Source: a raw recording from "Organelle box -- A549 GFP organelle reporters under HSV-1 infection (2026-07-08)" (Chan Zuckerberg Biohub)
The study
Live A549 human lung adenocarcinoma cells, each well carrying one GFP-tagged organelle marker, are left uninfected or infected with mCherry-tagged herpes simplex virus 1 (HSV-1) at MOI 3 and imaged on a spinning-disk confocal every 3 h.

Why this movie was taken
It is one field of well B3 (infected), one of 32 infected fields (wells B3, C3) and 18 uninfected control fields (wells A3, D3) filmed with this marker. It was not chosen for what it shows. Top left: GFP-tagged TOMM70, marking the mitochondrial outer membrane, as a maximum projection that may not span the cells' whole depth. Top right: label-free phase reconstructed from brightfield, one plane. Bottom left: the virus's mCherry, which fills infected cells, one plane. Bottom right: Hoechst (DNA), one plane. There are 7 frames, at 0, 3, 6, 9, 12, 15 and 18 h after virus was added; 0.351 µm per pixel. Fluorescence is reduced in size and shown with gamma 0.7 and fixed contrast; the brightest parts can saturate. Bleaching, drift and focus are not corrected, and cells can move, divide or detach unseen between frames.

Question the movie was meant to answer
Do mitochondria, cell shape, viral mCherry signal and nuclei change over 18 h after HSV-1 is added, and if so, when and in which cells?

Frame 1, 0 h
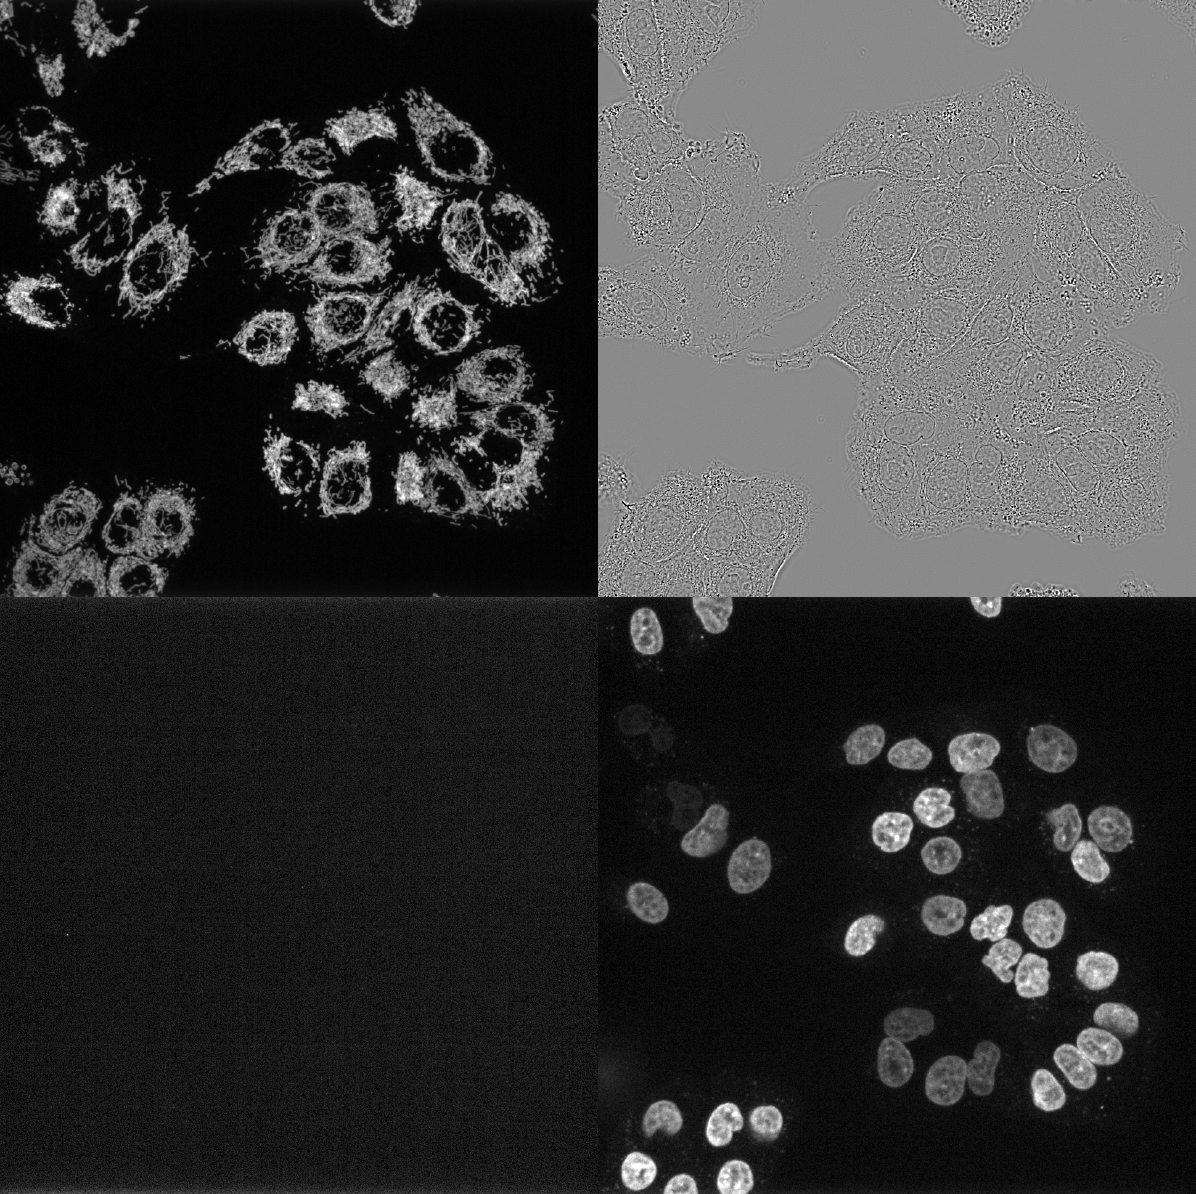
These A549 lung carcinoma cells are in their resting epithelial state, and nothing yet shows infection. They lie in flat islands joined at tight borders, with open substrate between. In each cell, TOMM70, an outer-membrane receptor that helps import proteins, outlines a mitochondrial network of threads and short rods. It is densest around the nucleus and sends loose pieces outward; threads that seem to cross nuclei probably lie above or below them in the projection. Such networks are normally kept in balance by fusion, fission and transport along microtubules, supplying ATP and hosting antiviral signalling.

From other work, HSV-1 capsids ride microtubules to nuclear pores and release their DNA into the nucleus, where viral genes switch on in waves and replication compartments push host chromatin aside. The virus also shuts down host protein synthesis and reorganises the cytoskeleton. The experiment asks whether mitochondria, cell shape and nuclei change along with this programme.

The mCherry signal is at background, as expected before viral genes have been expressed, so it cannot show which cells virus has already entered. Nuclei are mostly oval, some indented or lobed, with textured chromatin and dark nucleoli. A few at the island edge stain faintly, probably from uneven dye uptake or focal depth. No mitotic figure is clear.

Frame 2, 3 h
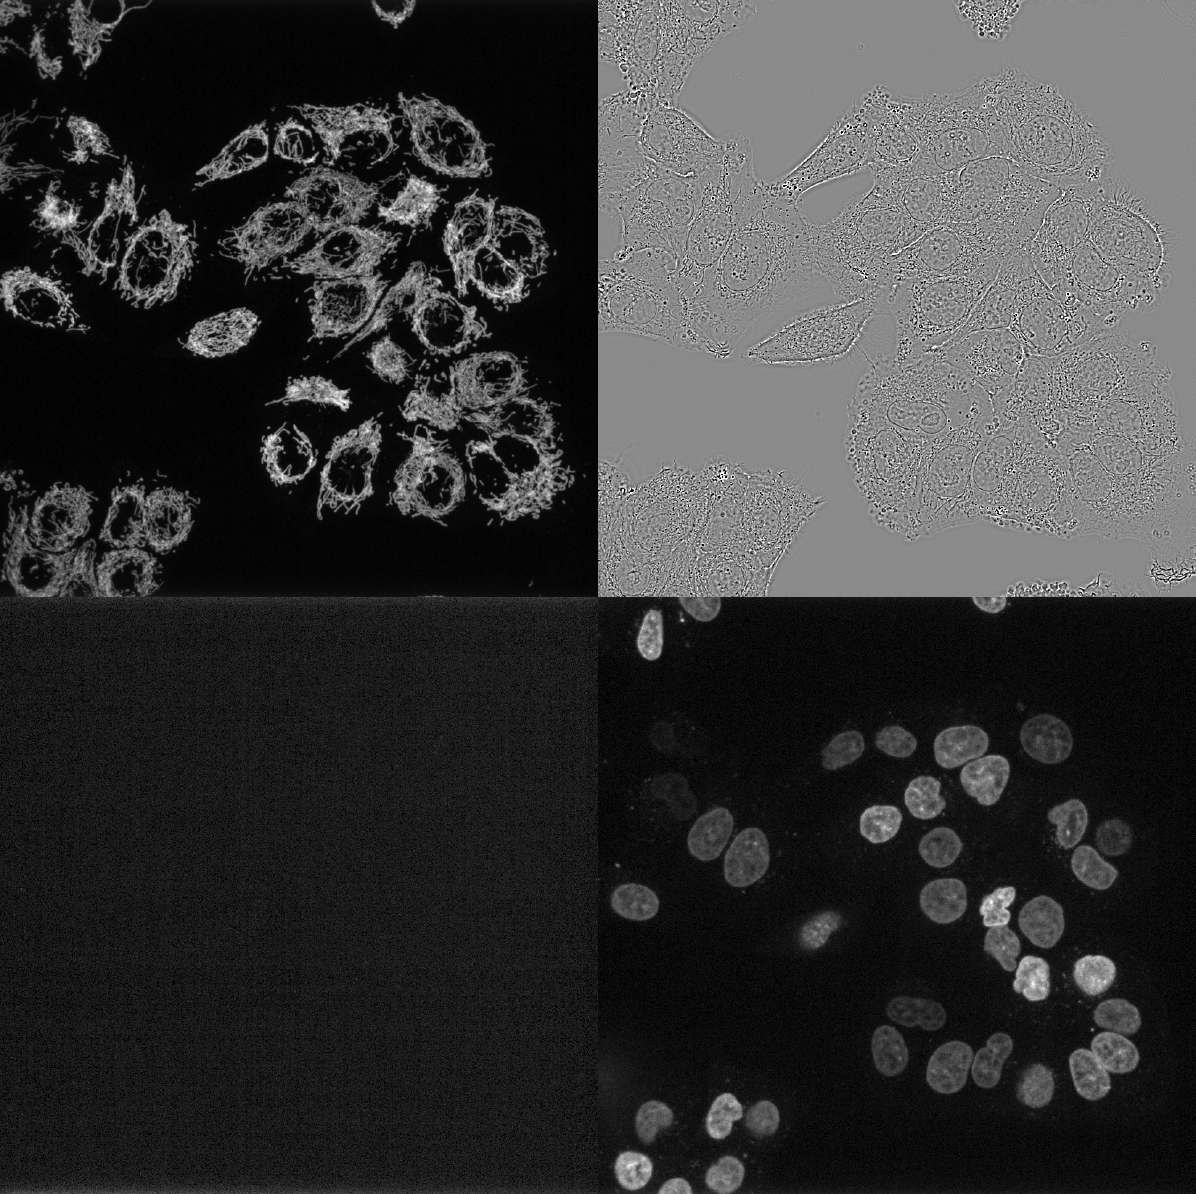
The mitochondrial networks have shifted toward longer threads. In many cells the short rods and loose peripheral pieces seen at 0 h are now longer, smoother tubules, some running along the cell's long axis, and free tips per length of tubule fall by about 15%. This suggests that fusion is outpacing fission. Two other infected fields show the same fall, while three uninfected fields do not, so routine handling is a weaker explanation than the inoculum. In other work HSV-1 infection elongates and branches mitochondria [PMC9262197]; early viral stress or host shutoff is my guess at the cause here, and differences between wells remain possible.

Some cells are also moving or pulling in. The edge cell with a long tail has pulled off the main island and become a compact spindle: its nucleus has travelled about 15 µm toward the tail's tip, which stayed put, so the tail probably led the movement. Fine fibres mark where it was attached. A cell on the opposite edge has retracted, also leaving fibres.

Viral mCherry remains at background, so no cell can yet be called infected. Nuclear Hoechst has dropped by about half, more than in the uninfected fields, yet without displaced chromatin; dye exposure could differ between wells.

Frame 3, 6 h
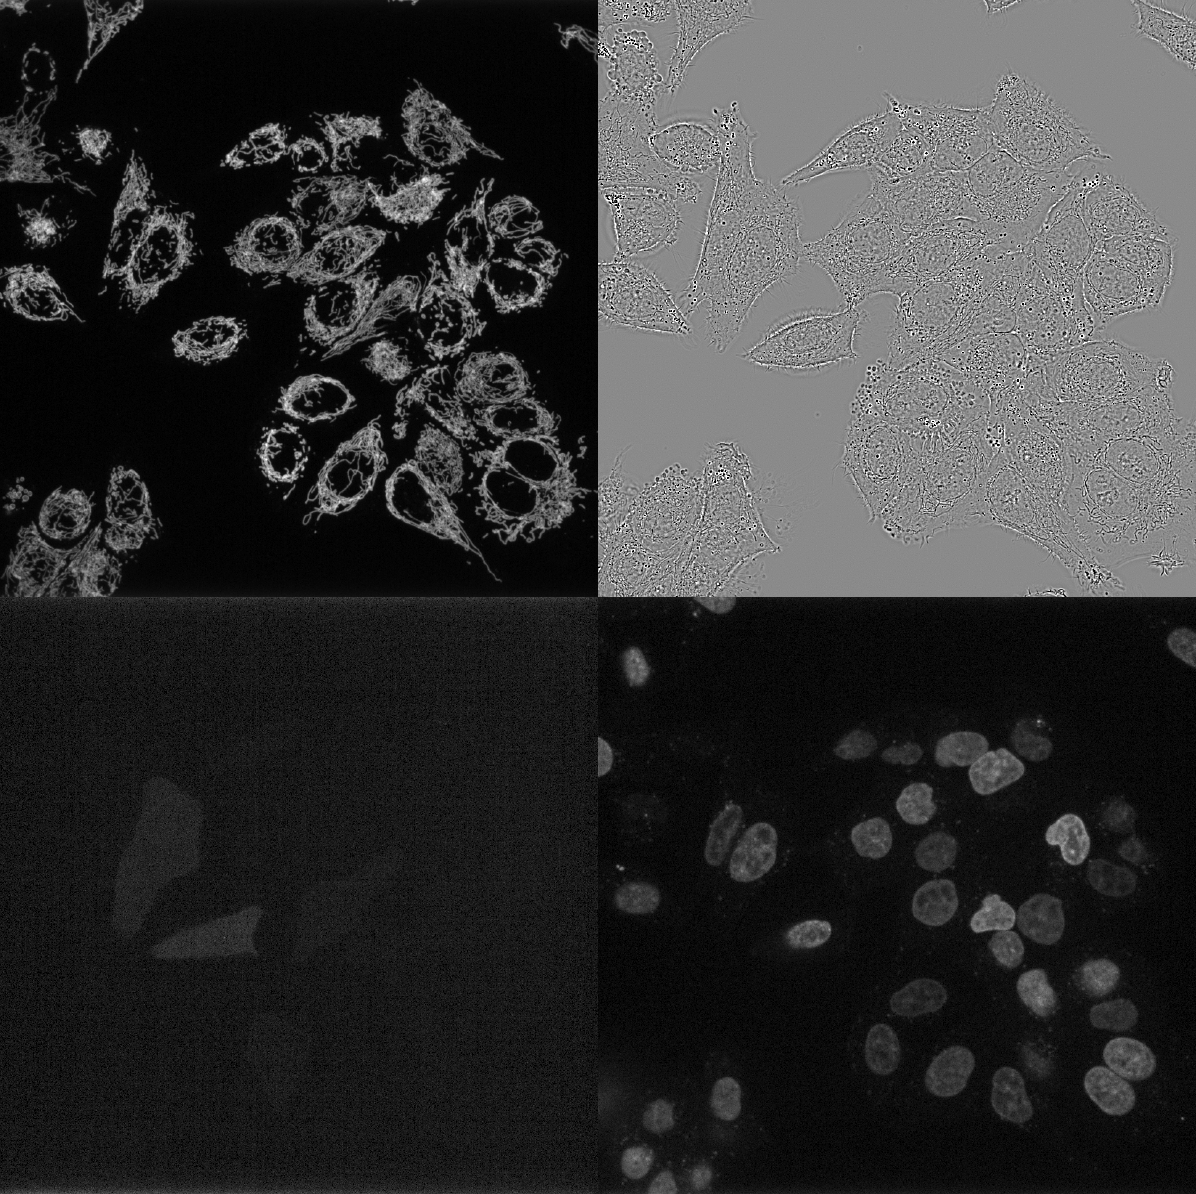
Viral gene expression has now become detectable, but unevenly. Diffuse mCherry fills the compact spindle cell and one member of a touching pair beside it; the partner's nucleus lies outside the filled area and is little above background. At least two cells in the main island are fainter, and the tapered upper-island cell is only just detectable. At MOI 3 most cells should receive virus, so the spread probably reflects differences in dose, entry time or how quickly viral genomes become active; in other work HSV-1 onset varies between cells by more than 3 h [PMC5671993]. Dark cells may still be infected.

Mitochondria remain largely tubular, with still fewer free tips than at 3 h. The spindle's network has opened from a dense lengthwise weave into a looser ring around the nucleus, perhaps partly because the cell flattened. Similar perinuclear rings and long tubules occur in mCherry-dark cells, while a few cells hold shorter pieces, so no mitochondrial form yet tracks with viral signal.

Cells are still moving: one at the island's lower edge has extended a tail carrying mitochondria. The nucleus of the mCherry-positive pair member shows distinct dark areas, which could be nucleoli or early replication compartments; Hoechst alone cannot distinguish them.

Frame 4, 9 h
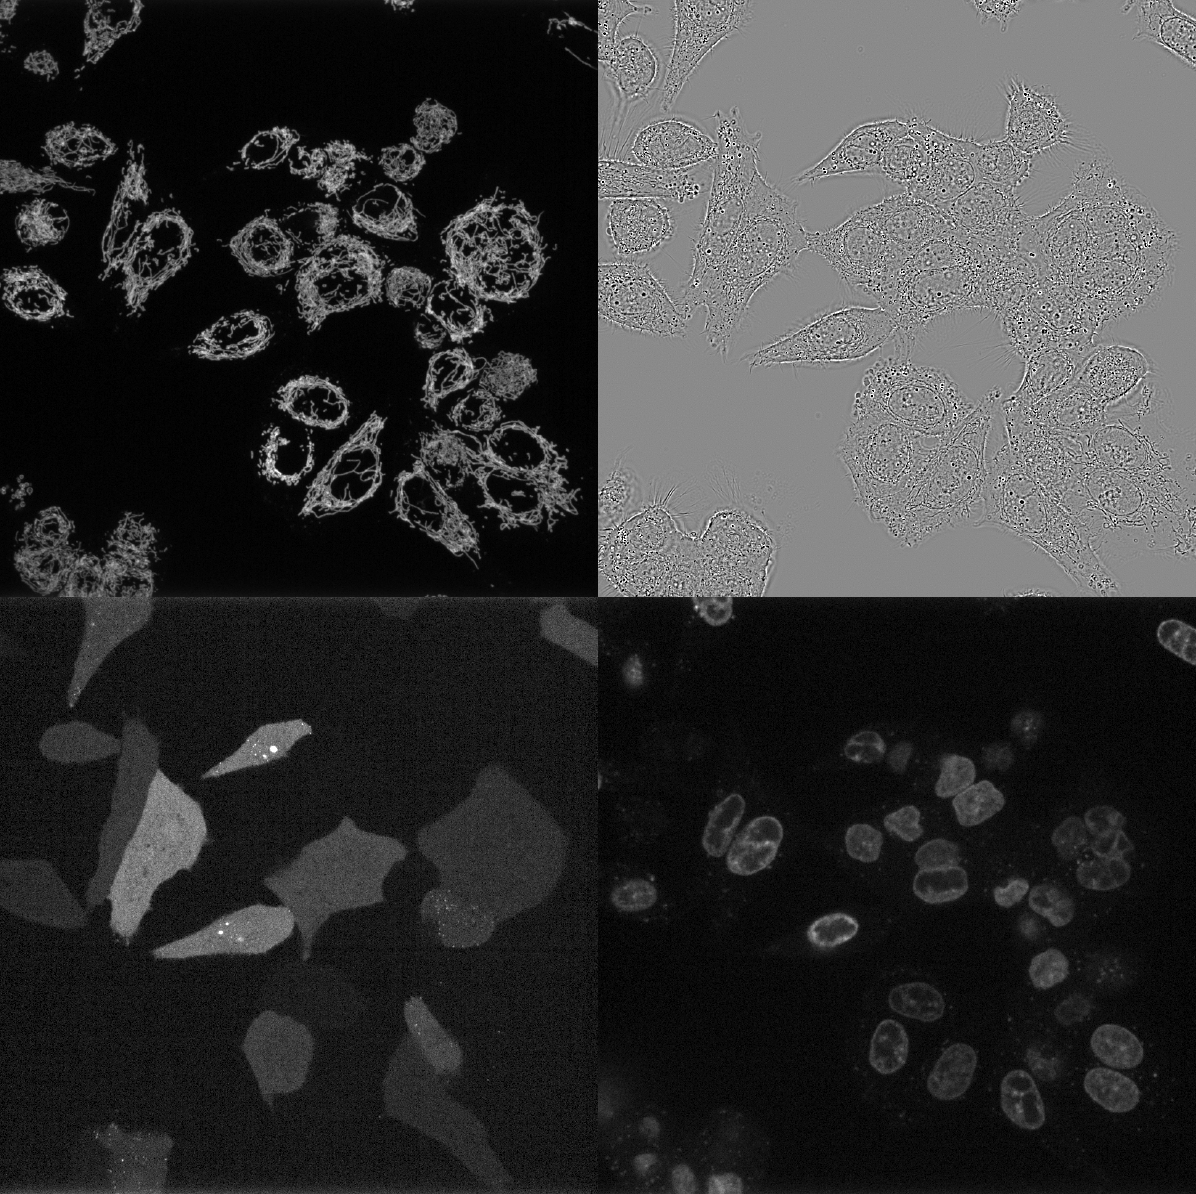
Infection has moved into a widespread expression phase. Diffuse mCherry now fills many cells. It is strongest in the spindle, in the brighter pair member and in the tapered upper cell, which has caught up from almost nothing; the pair's second cell is newly and more weakly positive. A few cells contain bright puncta of unknown identity.

Nuclei now track with the virus: in the spindle cell, the adjacent pair and several other positives, Hoechst forms a rim or bands around large dark areas. Growing viral replication compartments probably push host chromatin outward, whereas the paired nuclei in the mCherry-dark lower island remain more even.

Some neighbours have probably fused. At the island's outer side, the borders between cells have vanished in phase, and several separate mitochondrial networks have become one large network around clustered nuclei, with uniform mCherry; a central two-nucleus cell looks similar. Viral glycoproteins can drive fusion, but overlap or movement remains possible.

Mitochondria stay mostly tubular. One positive cell has short, bright pieces, but had them before. The island has opened a gap, and cells now cover less of the substrate, whereas uninfected cells keep spreading. An mCherry-dark edge cell has rounded up onto fibres, so retraction is not confined to visible expressers.

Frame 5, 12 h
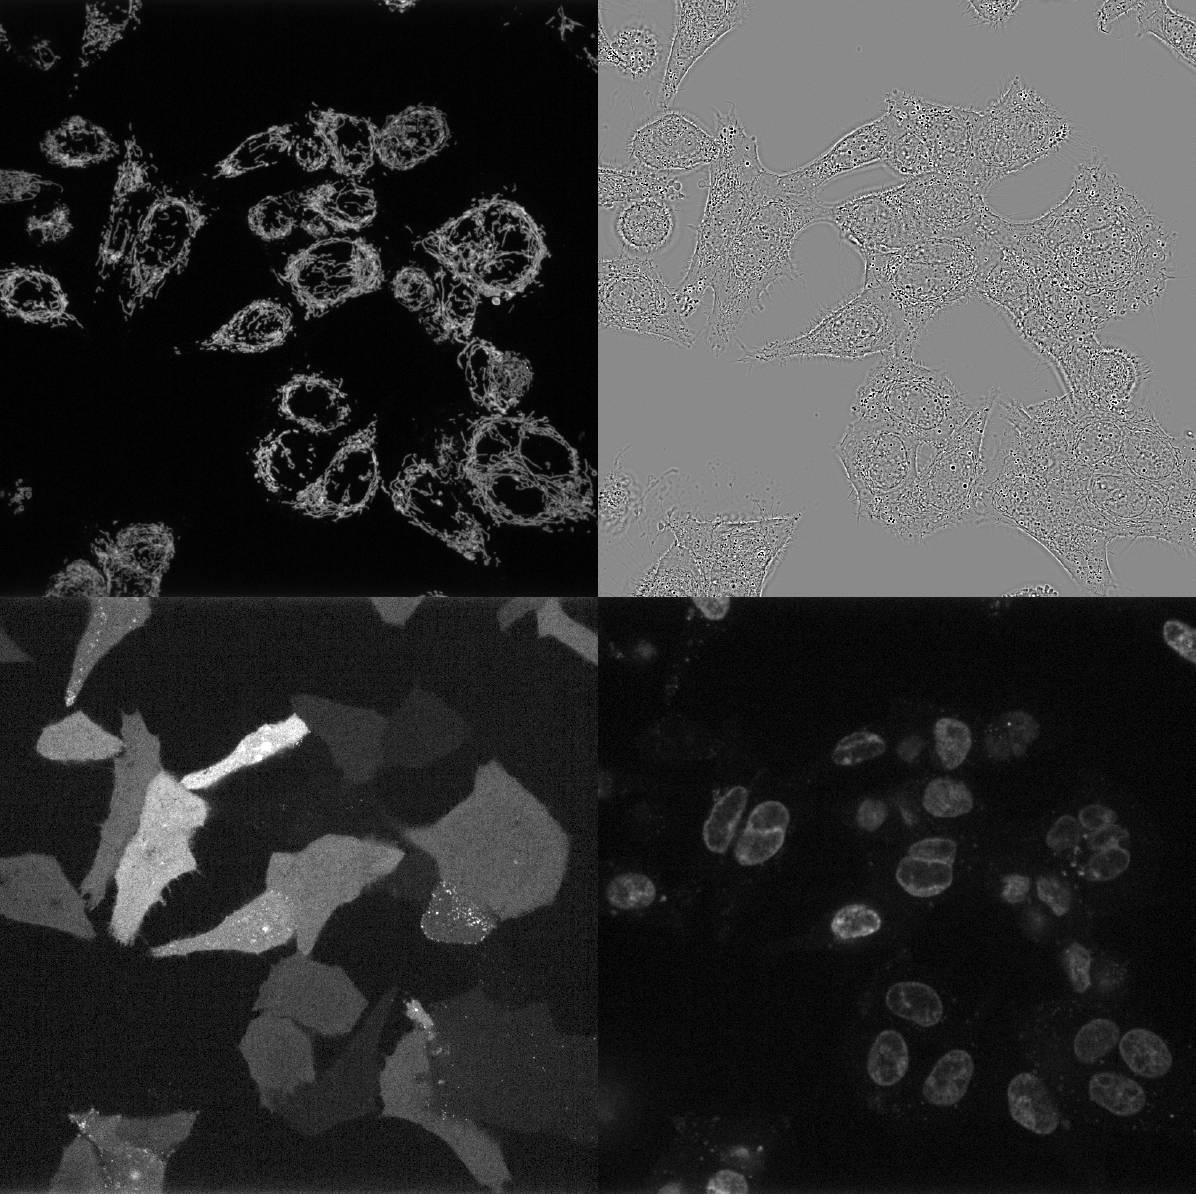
Viral expression is still building and spreading. The early positives brighten, and the tapered upper-island cell, about 2.5 times brighter than at 9 h, now outshines them all, while faint diffuse mCherry appears in two neighbours behind it and in several lower-island cells. Those late cells more likely reflect slow viral gene expression than a second round of infection, though timing cannot exclude the latter.

Another likely fusion appears in the lower island. Neighbouring mitochondrial networks have become one large mesh around three nuclei, under even, weak mCherry, as expected if their cytoplasm is now shared. At the upper edge, where two small rounded cells stood, one spread cell now holds a single mitochondrial ring around a lobed or double nucleus; it may be a further fusion, or one cell spreading back over its neighbour. Retraction there was therefore reversible.

Mitochondria are beginning to shorten. A lower-island cell, newly mCherry-positive, its positive neighbour at the gap and the early pair have traded long threads for shorter pieces, suggesting more fission, yet the lower multinucleate cell keeps long tubules. Viral signal alone therefore doesn't predict shape.

The island's parts stay joined by narrow bridges, suggesting contraction or weakened adhesion. Puncta multiply in the small cell beside the large fused one; their identity remains unknown.

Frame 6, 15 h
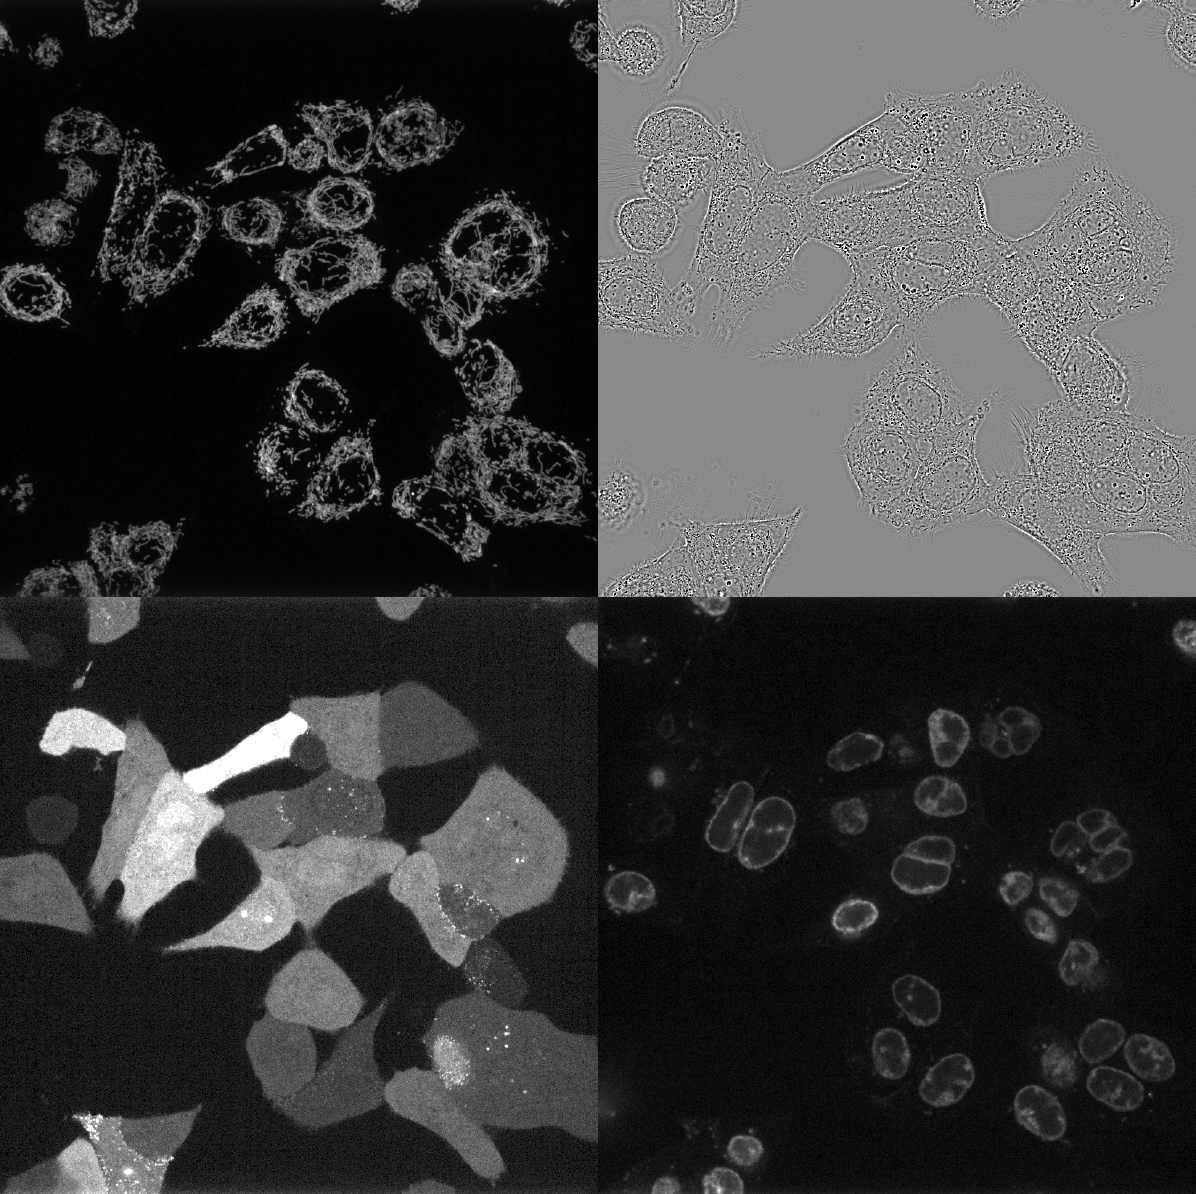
The infection has reached nearly every cell in the island. The late expressers are catching up: the two upper-island neighbours and the lower multinucleate cell brighten, and mCherry rises clearly in the central cells. A previously faint cell beside the large fused one has overtaken it; the brightness steps down at their shared border, so rapid expression of its own explains this better than shared cytoplasm.

Nuclei show the same advance. Rims and bands around dark interiors now extend to late cells, including the multinucleate one, and the early pair look larger, consistent with expanding replication compartments, though sharper focus may contribute.

Mitochondria have shortened more widely. The lower multinucleate cell has exchanged many long tubules for a finer, patchier mesh, so its exemption at 12 h was probably a delay. Fission or reduced fusion could produce this.

A cell near the upper edge has withdrawn its tail, leaving mCherry-positive fragments, while its neighbour has doubled in brightness without shrinking. Puncta now line some cell borders, perhaps virus-rich material or vesicles, and a small puncta-filled cell with its own nucleus lies against or over the lower multinucleate cell. The spindle cell has two large foci over its nucleus. None of these structures is identified.

